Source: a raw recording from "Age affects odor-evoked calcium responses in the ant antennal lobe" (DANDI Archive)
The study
The authors image calcium in the antennal lobe of living clonal raider ants (Ooceraea biroi) to ask whether odour coding differs between young, nurse-like workers (about two weeks old) and older, forager-like workers (about two months old). Ants received one of five general odorants, one of two alarm pheromones or paraffin oil solvent.

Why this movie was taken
It is one of many recordings in the collection, not chosen for what it shows. A 61-day-old clonal line B worker was given 48% ethylpyrazine, a general odorant, triggered from 2.4 to 7.4 s. GCaMP6s (brighter when calcium rises) is in Orco-positive olfactory sensory axons in the glomeruli. Right antennal lobe; up is lateral, right is anterior, though the picture may be rotated or mirrored. Top row: mean of 4 planes 25-70 µm deep; bottom row: 85-130 µm. Left: fluorescence; right: dF/F against the first 3 volumes (dark grey none, brighter a rise, black a fall). 40 volumes, 1.21 s apart, 0 to 47.18 s; 0.385 µm per pixel. Aligned in x and y only: depth shifts can cause flicker or mottling, and bleaching is uncorrected. Glomeruli outside these planes are missed.

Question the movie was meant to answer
Does calcium in the antennal lobe change around the ethylpyrazine stimulus in this older ant and, if so, where, when and in which direction?

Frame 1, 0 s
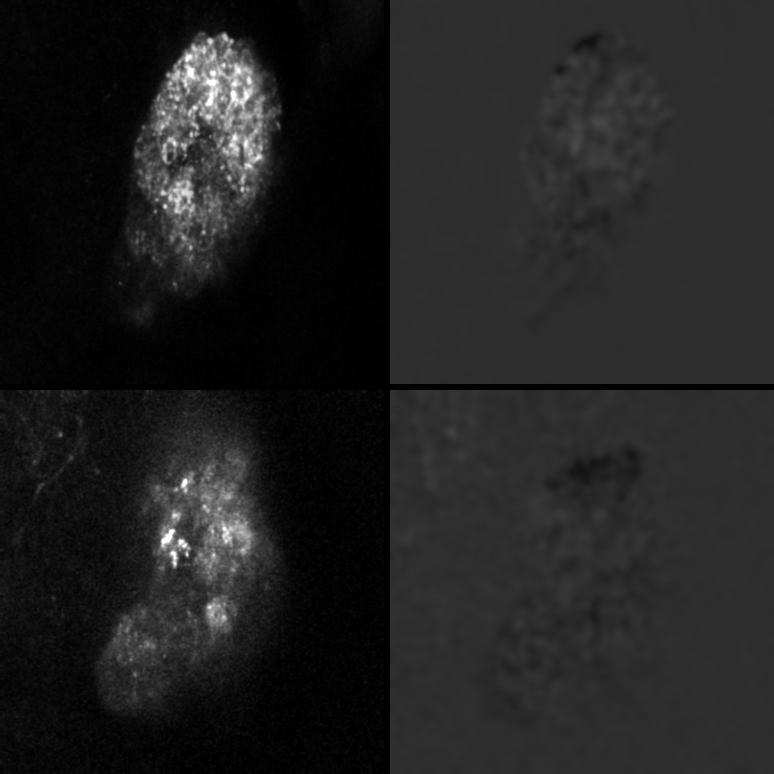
Orco-positive olfactory neurons in the antenna send axons into the antennal lobe, where axons of neurons sharing a receptor generally converge in one glomerulus. Clonal raider ants have roughly 500 glomeruli, so an odour can be represented by which few become active. Spikes arriving at the terminals open calcium channels, and the calcium drives transmitter release onto projection neurons and local interneurons. GCaMP6s sits in the sensory axons, so it reports the input to the lobe rather than its output. Ethylpyrazine, triggered at 2.4 s, will test which inputs a 61-day-old, forager-like worker recruits.

The lobe is now at rest. Resting GCaMP6s fluorescence shows densely packed, speckled axon terminals in the superficial planes; the deeper planes show patchier neuropil, a few intense clumps and a dimmer, rounded medial region. These differences probably reflect axon density, indicator level and resting calcium, and do not by themselves mean odour activity. dF/F is nearly flat, with small negative patches at the lateral end at both depths. Because this volume belongs to its own three-volume baseline, those patches mean only that it is slightly dimmer there than the next two, through a small depth shift or spontaneous fluctuation; no odour has yet been delivered.

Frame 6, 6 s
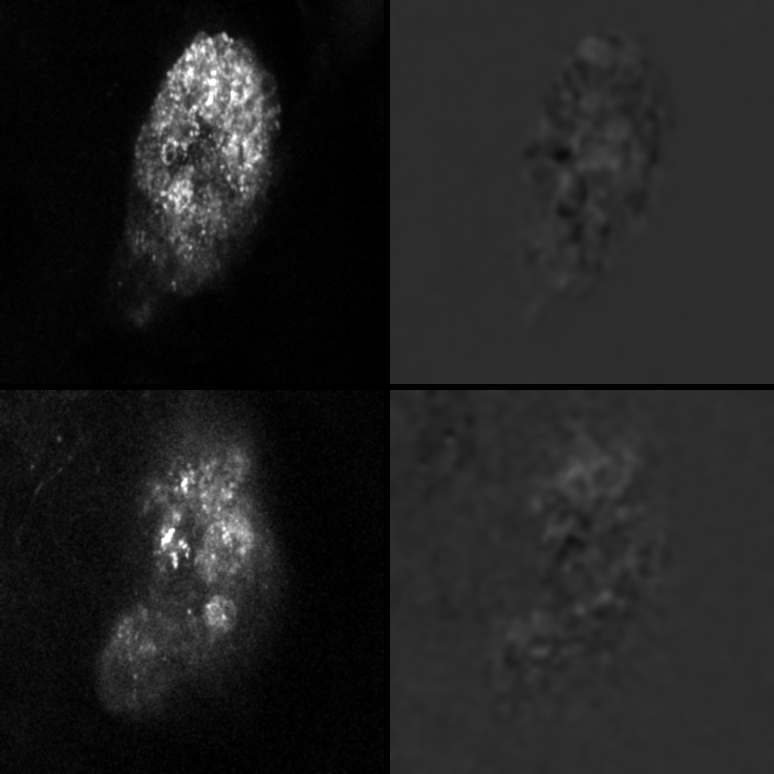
About 3.6 s after the trigger, the sensory axons show no calcium rise that stands clear of the resting flicker. In the deeper planes, the lateral terminals swing from a fall at 4 s to a faint rise at 5 and 6 s, but they had already gone from dim to bright between 0 and 2 s, before odour could plausibly have acted. At 5 s, a rounded glomerulus farther medially showed a bright edge beside a dark one, which suggests that tissue shifted rather than that the terminals filled with calcium. The superficial lobe now has weak, rounded lighter patches laterally and centrally, with darker ones medial to them; these are candidates only if they persist.

GCaMP6s generally rises within hundreds of milliseconds, so strong, prompt input should already be visible. Ethylpyrazine may be reaching the antenna late, driving its receptor neurons weakly, or recruiting a few glomeruli diluted by plane averaging or outside these depths.

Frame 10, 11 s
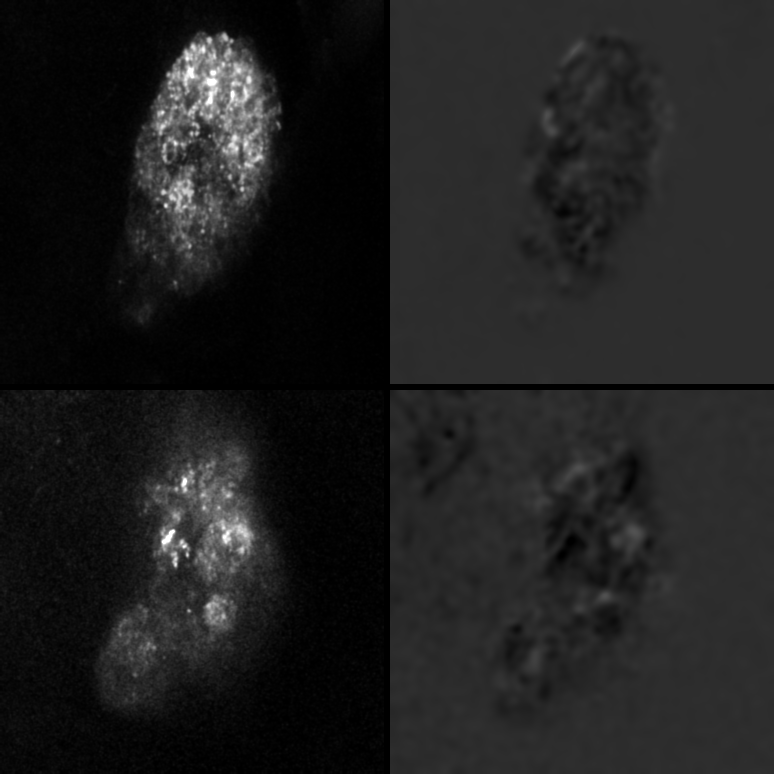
One compact group of deep terminals, on the anterior side midway along the lobe, is probably taking up calcium in response to ethylpyrazine. It edges about 7% above baseline at 7 s and climbs to 10% at 8 s and 17% at 11 s, while its surroundings stay level. This is the first rise to build over several volumes, and it fits one glomerulus or a few neighbours receiving odour-driven input. Starting nearly 5 s after the trigger need not make it an offset response: in this ant's other ethylpyrazine trial and in two other older ants, a compact deep group in a similar anterior place first brightens at 6 s, so odour probably takes a few seconds to reach the antenna. Those rises are several times larger, so drive here may be weaker, or calcium may already have been raised.

The brain also drifts as falls deepen elsewhere. The anterior-lateral terminals darken from 7 s, most at 10 s, then partly recover, while the small, rounded medial glomerulus keeps its bright-edge, dark-edge pair. Receptor-neuron inhibition or presynaptic GABA could lower terminal calcium, but depth movement explains paired edges better. The superficial lobe is now mostly slightly below baseline, so its earlier lighter patches did not persist; drift or bleaching probably contributes.

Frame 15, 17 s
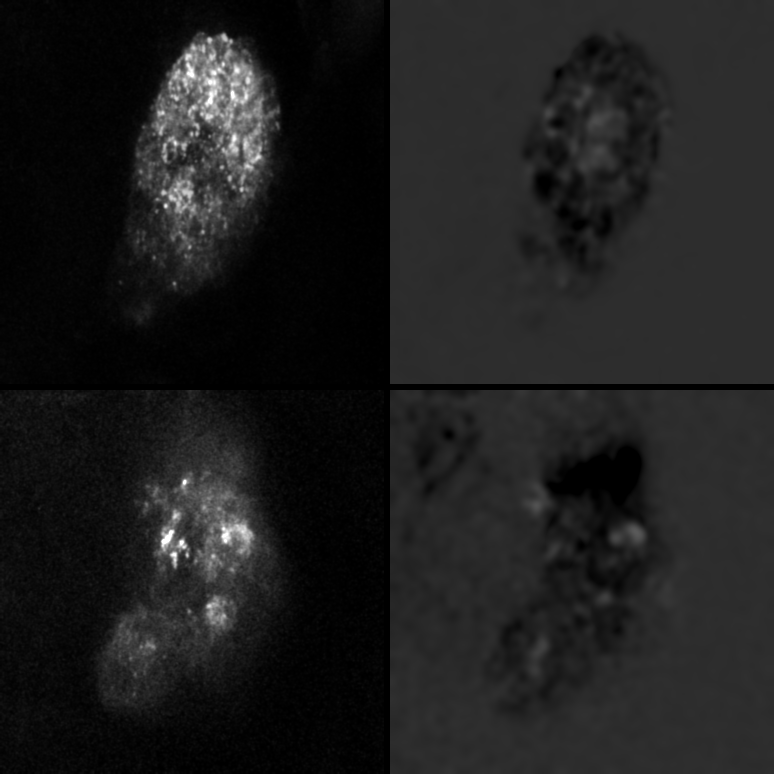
The compact anterior group of deep terminals is still gaining calcium after the odour has ended. It stays above baseline in every volume from 11 to 17 s, peaks near 25% at 16 s and sharpens into a rounded, two-lobed spot, matching a locally brighter area in the resting fluorescence. This fits sustained calcium in one glomerulus or two neighbours, perhaps from lingering odour or prolonged receptor-neuron firing; GCaMP6s decay alone is unlikely to hold it up nearly 10 s after offset. The matching site shows no such build-up when the same ant receives ethanol, which favours an odour-specific input over drift that happens in every trial.

The lateral deep terminals dim abruptly at 13 s, partly recover by 15-16 s except at the anterior corner, then dim again at 17 s. The superficial lobe becomes mottled in those same volumes, so brain movement in depth explains this better than repeated inhibition. The anterior spot survives both displacements, which also favours calcium over a transient shift. A faint central superficial rise and a small posterior-lateral deep one, seen in one or two volumes, need to persist.

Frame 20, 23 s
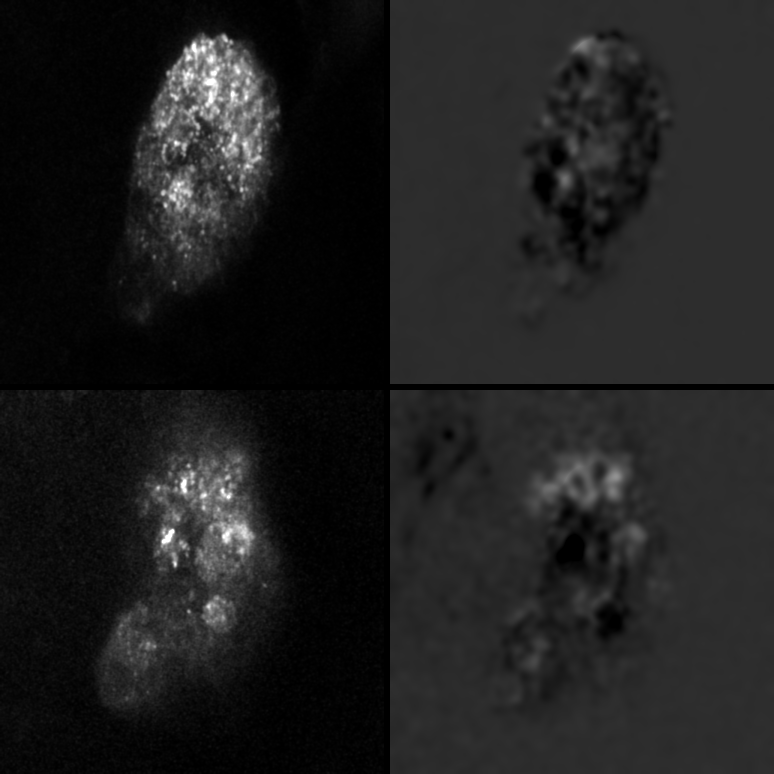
The brain is probably still moving in depth, and this now hides any late change in the lateral sensory axons. The deep lateral terminals are strongly below baseline at 17-18 s, mostly recover at 19 s with faint rises, fall again at 21 s and reach their brightest at 23 s. At 19 and 23 s, speckled axons reappear there in the resting fluorescence, as if shallower neuropil had entered these planes, while the intense posterior clump dims. At 23 s the small medial glomerulus also darkens. Such opposite, reversing changes fit displacement better than alternating excitation and inhibition.

The compact anterior terminals hold their calcium rise, still about 24% above baseline at 22 and 23 s, nearly 16 s after odour offset. They look less sharply two-lobed at 23 s, and a rounded body beside them becomes clearer at 19 and 23 s, so part of their signal may depend on depth. Long-lasting input is plausible, because the matching terminals in this ant's other ethylpyrazine trial also stayed bright this long, and in Drosophila calcium in receptor-neuron axons can outlast an odour (PMC5960692). The central superficial rise fades by 19-22 s and is not sustained. The small posterior-lateral deep rise persists at 11-15%, but it borders the shifting lateral axons and may be movement.

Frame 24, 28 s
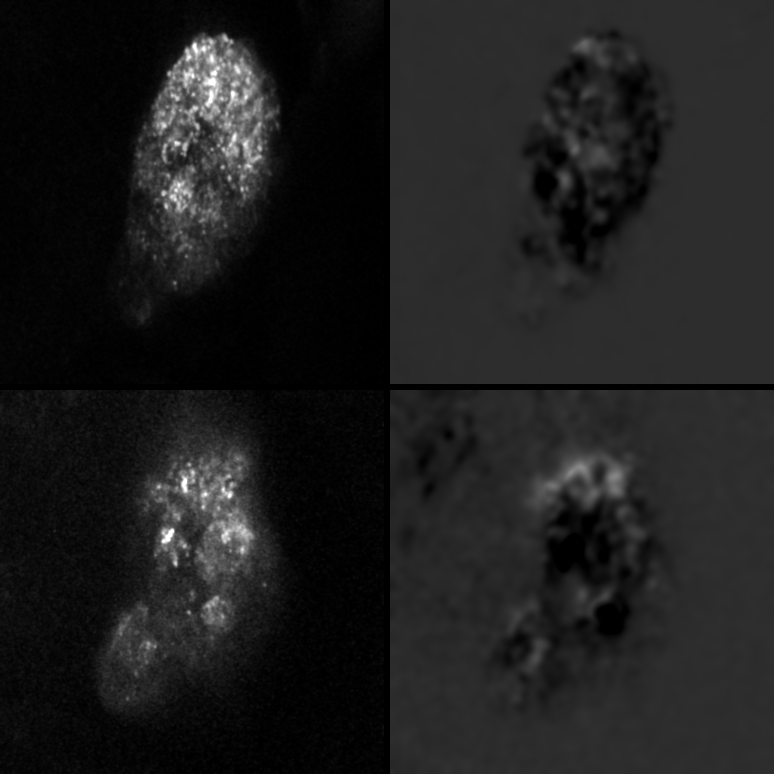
The brain has probably settled at a new depth rather than continuing to swing. The deep lateral axons stay above baseline in every volume from 23 to 28 s, and their rise follows the lobe's lateral margin and surrounds small dark centres. Just medial to them, terminals fall further below baseline, the intense posterior clump shrinks, and the small medial glomerulus stays dark and deepens. Lasting gains and losses side by side fit shallower, axon-rich neuropil replacing deeper neuropil in these planes. A lateral calcium rise with inhibition of its neighbours is possible, but starting about 15 s after odour offset makes it a poor match to the stimulus.

The compact anterior terminals keep about two-thirds of their rise until 27 s, then drop to about 8% above baseline at 28 s and look like a broken rim. Their surroundings darken over the same volumes, so they remain about as bright relative to neighbouring neuropil as at 23 s. Loss from the imaged depth therefore explains the fading better than calcium returning to rest, although a partial decline cannot be excluded. The superficial lobe stays mostly below baseline, with a faint central lighter patch and no new sustained input.

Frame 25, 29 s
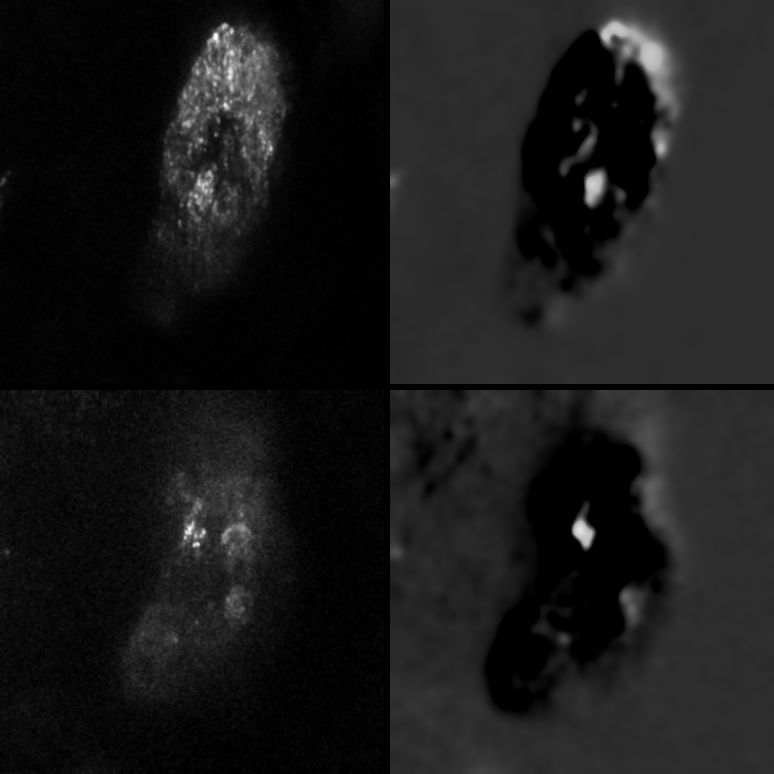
The whole antennal lobe lurches in this one volume, probably because the ant moved or muscles in her head or gut contracted; calcium entry into the axons cannot produce this pattern. Resting landmarks at both depths shift anteriorly together, including the intense posterior clump, the small medial glomerulus and the rounded medial region, while another fluorescent structure appears at the posterior edge of the field. Superficial terminals look streaked, as if still moving during the scan.

The apparent rises lie where bright tissue has landed on formerly dim positions: the deep central spot is the displaced clump, and the superficial anterior-lateral rim is the lobe's shifted margin. The near-total darkening is misplacement plus real loss of fluorescence from these planes, as the deep lateral axons almost vanish. That suggests movement in depth too, so it is not lobe-wide inhibition. My 28 s view that the brain had settled was wrong or short-lived. About 22 s after odour offset, this volume says nothing about ethylpyrazine.

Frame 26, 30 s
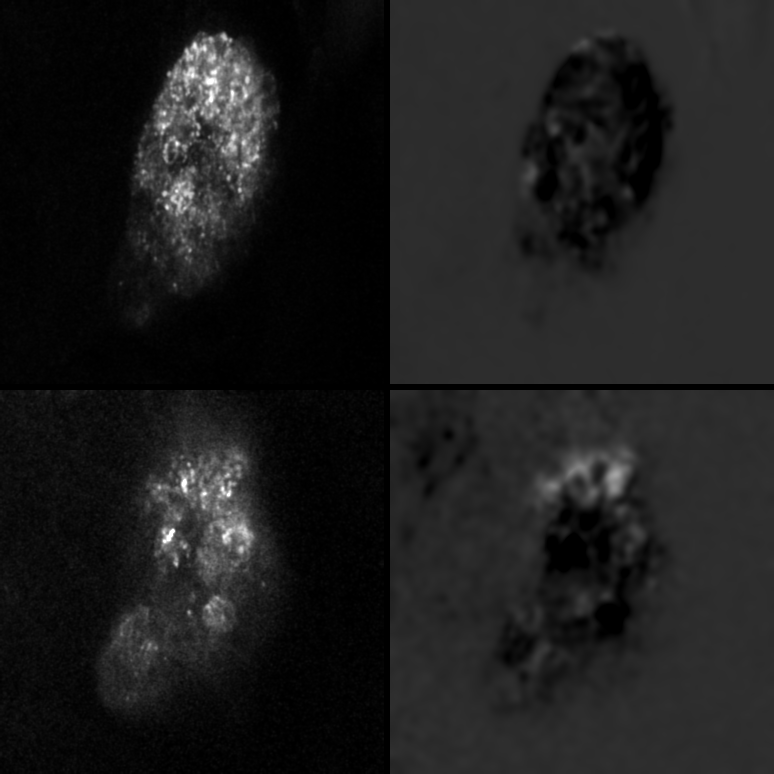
The brain springs back within one volume, about 1.2 s, as expected if a brief muscle contraction displaced elastic tissue. The intense clump, the small medial glomerulus and the rounded medial region return posteriorly together, and the deep lateral axons that had almost vanished are bright and speckled again. Such quick recovery rules out bleaching or damage as the main cause of the darkening at 29 s, and the shared movement of the landmarks argues against calcium silencing.

The lobe does not return to its starting depth. The deep lateral rise again surrounds small dark centres, with strong falls just medial to it and at the small medial glomerulus, much as at 28 s. My 29 s correction was therefore too strong: the offset persists, interrupted by a lurch. The compact anterior terminals show only a faint, broken rim, and the superficial lobe is mostly below baseline, especially anteriorly. No new odour-related input is evident.

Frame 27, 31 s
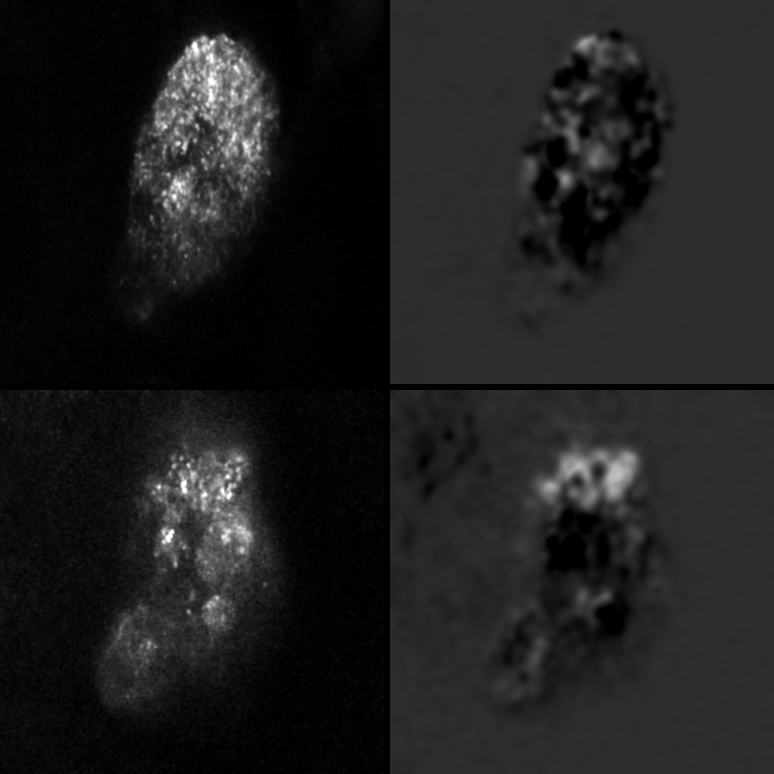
The brain has probably moved farther along its existing depth offset after the lurch, rather than settling back toward its starting position. The deep lateral axons become brighter and their rise fills out along the lateral margin, yet it keeps the same small dark centres and sharp border with the falls medial to it. Calcium could also strengthen a fixed pattern like this, but the superficial lobe changes in the same volume: its resting axon texture becomes finer and more even, and small rises appear among deepening falls, including at the lateral tip and centrally. Mixed gains and losses at both depths fit different neuropil entering the planes better than new receptor-neuron firing about 24 s after odour offset.

The compact anterior terminals keep a faint rise, about 10% above baseline, although their rounded body looks more diffuse at rest and the neuropil around them is below baseline. Some odour-driven calcium may therefore persist there, but the depth offset prevents a clean measure of its decay.

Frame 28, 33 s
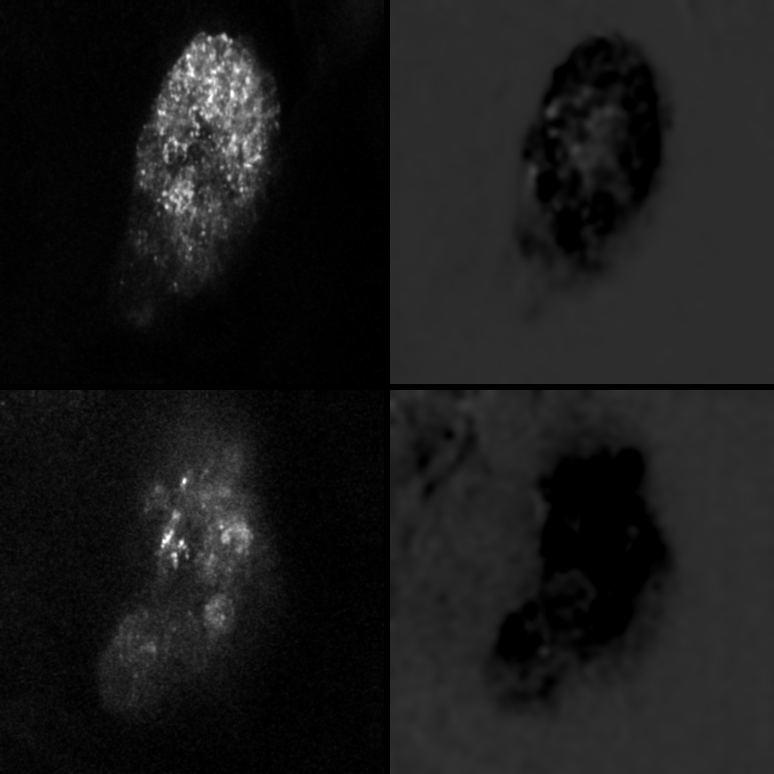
The brain has probably lurched again, with movement in depth as well as sideways, so the deep planes no longer sample the lateral axons that were bright at 31 s. Those speckled axons almost disappear within one volume and their signal falls far below baseline, with most of the deep lobe darkening too. The intense clump, small medial glomerulus and rounded medial region appear near their 31 s positions only because alignment has removed an anterior shift of about 3.5 µm in the deep lobe. The lateral axons still vanish after that correction, which points to movement in depth.

The clump also becomes conspicuous and elongated again, opposite to its shrinkage while the lateral axons were filling in. This fits deeper tissue entering the planes, reversing the drift I inferred at 31 s and overshooting the baseline depth. Widespread presynaptic inhibition is a weaker explanation, because superficial axons remain well textured at rest; they merely lose their scattered small rises, leaving a faint central patch inside a darker rim. About 25 s after odour offset, no new input is evident.

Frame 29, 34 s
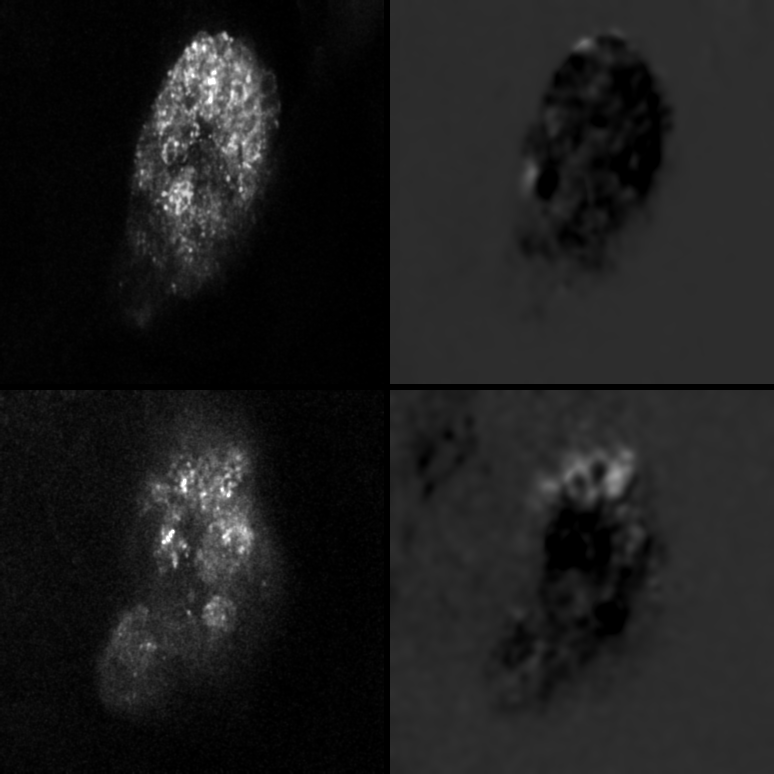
The brain has probably sprung back from its second lurch, much as it did between 29 and 30 s, so the near-total darkening at 33 s was again brief displacement rather than inhibition. The deep lateral axons are speckled and bright again within one volume, and their rise surrounds two small dark centres beside the same strong falls just medial to it. The intense clump shortens as they return, the same inverse pairing as before. Calcium entry would be unlikely to rebuild this pattern so exactly after each lurch.

The ringed centres may reflect glomerular structure: in honeybees, sensory axons end mainly in a glomerulus's outer layer. Small ring-like profiles are also clearer in the superficial axons.

Superficially, the faint central patch disappears, and a bright edge beside a dark body at the posterior margin suggests a shifted glomerulus. The compact anterior terminals show only a faint patch. About 27 s after odour offset, no new input is evident.

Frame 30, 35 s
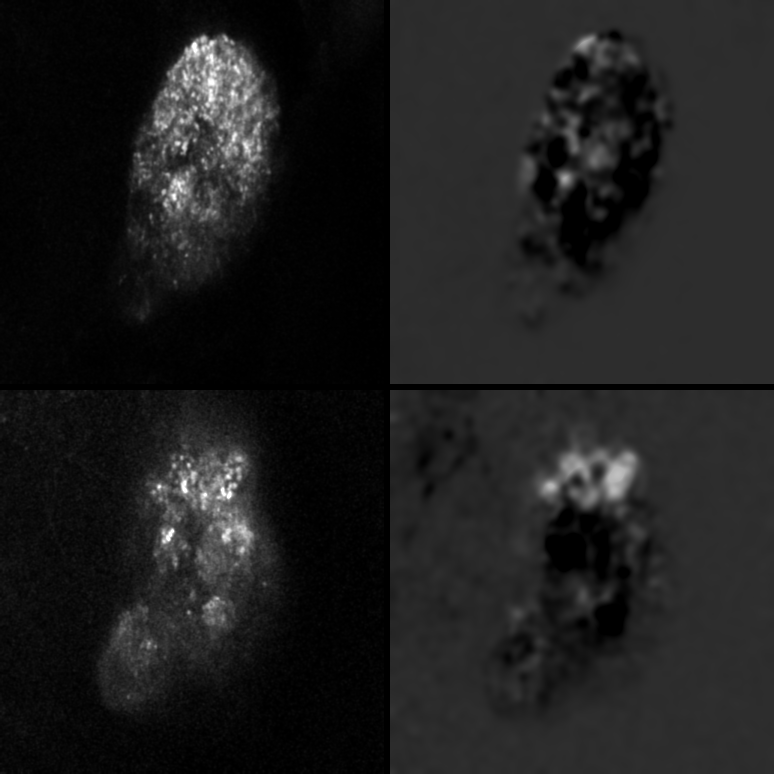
The brain is probably completing its rebound from the second lurch, moving the lobe farther along the same depth offset. The deep lateral axons brighten again and their rise fills in, most strongly at the anterior and posterior ends of the lateral band, while the two dark centres narrow but stay in place. The intense clump shrinks and the small medial glomerulus stays dark at the same time. In the superficial lobe, axon texture becomes finer, the ring-like profiles of 34 s become indistinct and small central rises return among deepening falls.

The same sequence followed the first lurch, from 30 to 31 s, so 34 s was only a partial return. Two similar recoveries suggest a fast recoil followed by slower settling, perhaps because the tissue is viscoelastic. Renewed receptor-neuron firing would not readily explain the coordinated changes at both depths. The compact anterior terminals do not fade further; they hold a faint rise of about 8% amid darker neighbours. About 28 s after odour offset no new input is evident.

